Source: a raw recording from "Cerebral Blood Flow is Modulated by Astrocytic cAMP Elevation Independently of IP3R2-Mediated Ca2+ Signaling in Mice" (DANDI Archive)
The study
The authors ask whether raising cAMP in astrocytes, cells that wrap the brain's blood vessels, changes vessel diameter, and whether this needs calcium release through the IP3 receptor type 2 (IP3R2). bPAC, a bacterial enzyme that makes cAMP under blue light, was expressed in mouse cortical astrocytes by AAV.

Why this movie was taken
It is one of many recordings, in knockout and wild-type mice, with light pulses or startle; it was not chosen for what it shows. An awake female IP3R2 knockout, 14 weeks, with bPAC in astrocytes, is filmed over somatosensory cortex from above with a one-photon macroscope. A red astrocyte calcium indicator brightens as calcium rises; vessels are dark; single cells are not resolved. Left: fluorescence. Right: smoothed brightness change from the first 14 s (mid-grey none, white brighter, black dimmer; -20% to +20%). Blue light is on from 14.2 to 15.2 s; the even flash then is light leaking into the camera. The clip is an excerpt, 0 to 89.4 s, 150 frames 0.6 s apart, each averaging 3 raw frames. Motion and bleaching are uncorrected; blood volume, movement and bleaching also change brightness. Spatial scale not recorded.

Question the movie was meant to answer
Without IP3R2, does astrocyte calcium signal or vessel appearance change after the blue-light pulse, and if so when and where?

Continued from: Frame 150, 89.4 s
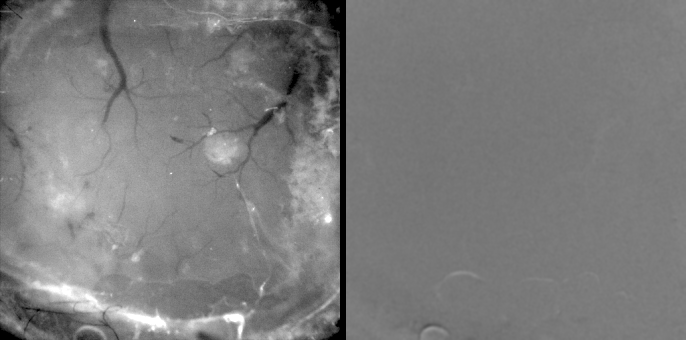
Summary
Astrocytes wrap cortical vessels and can influence their tone. Here blue light should make bPAC raise astrocyte cAMP in cells lacking IP3R2, their main known route of calcium release from stores. cAMP itself is not reported.

Until 13.8 s the pooled calcium signal stayed within about a percent of baseline, and the large trunks briefly darkened and lightened together. At 14.4 and 15.0 s leaked light hid any response. At 15.6 s the cortex was already about 1.5% above baseline, and 3% on the side away from the large branching vessel. It held at 3.5 to 4% from 16.8 to 18 s and was almost neutral by 21.0 s. The rise was broad, without a moving front. A rebound of about 1.5% at 22.2 s repeated its uneven pattern and came with lighter trunks.

Thereafter tissue and trunks wavered repeatedly to 89.4 s, probably through small changes in absorbing blood, while the tissue settled about a percent below baseline. Vessel outlines never visibly changed.

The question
The movie answers this partly. Without IP3R2, the signal over astrocytes does rise after the pulse, from 15.6 s to about 21 s. It covers most of the cortex, reaching about 6% on the side away from the large branching vessel beside the bright round patch and 2.5% near that vessel. Frames at 16.2, 19.2 and 21.0 s show its rise and fall; 15.0 s is still contaminated by light. Similar rises of about 2 to 12%, peaking two to five seconds after the pulse, appear in four other recordings of this dataset: another of this mouse, two more knockout recordings and one wild-type. The rise is therefore tied to the pulse, though that does not separate cAMP from light. Calcium may contribute, but less blood or arousal could too.

The trunks lighten at 16.2 s and the branching trunk darkens near 19 s, both about twice as strongly as before the light. Blue light alone can dilate arterioles (PMC5290324), so this is not specific to cAMP. No sustained dilation or constriction is visible at 28.2, 53.4 or 89.4 s.

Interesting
1. The large trunks lighten repeatedly and irregularly, near 7 s and again at 30.0, 34.8, 53.4, 64.8 and 86.4 s, more strongly after the light than before. This could be vasomotion or arousal-linked tone. I am confident of the recurrence, and that sideways movement does not cause it, but not of its cause. Diameter measurements at higher resolution, haemoglobin imaging and pupil or whisker tracking would test it.

2. The two trunks mostly change together and tend to turn slightly ahead of the tissue, by up to about half a second, which suggests that blood volume drives much of the late wavering. At 78 s one trunk lightens alone. My confidence is moderate. Haemoglobin-corrected calcium imaging, with two-photon imaging of single vessels, could separate blood from calcium.

3. The post-light rise is uneven, and two bright resting patches rise less at 16.2 s. The same pattern recurs in another recording of this mouse, so it probably reflects a fixed feature such as bPAC or indicator expression, light delivery or non-calcium fluorescence. The pattern is fairly certain, its meaning uncertain. Expression histology and indicator-only animals given the same light would test it.

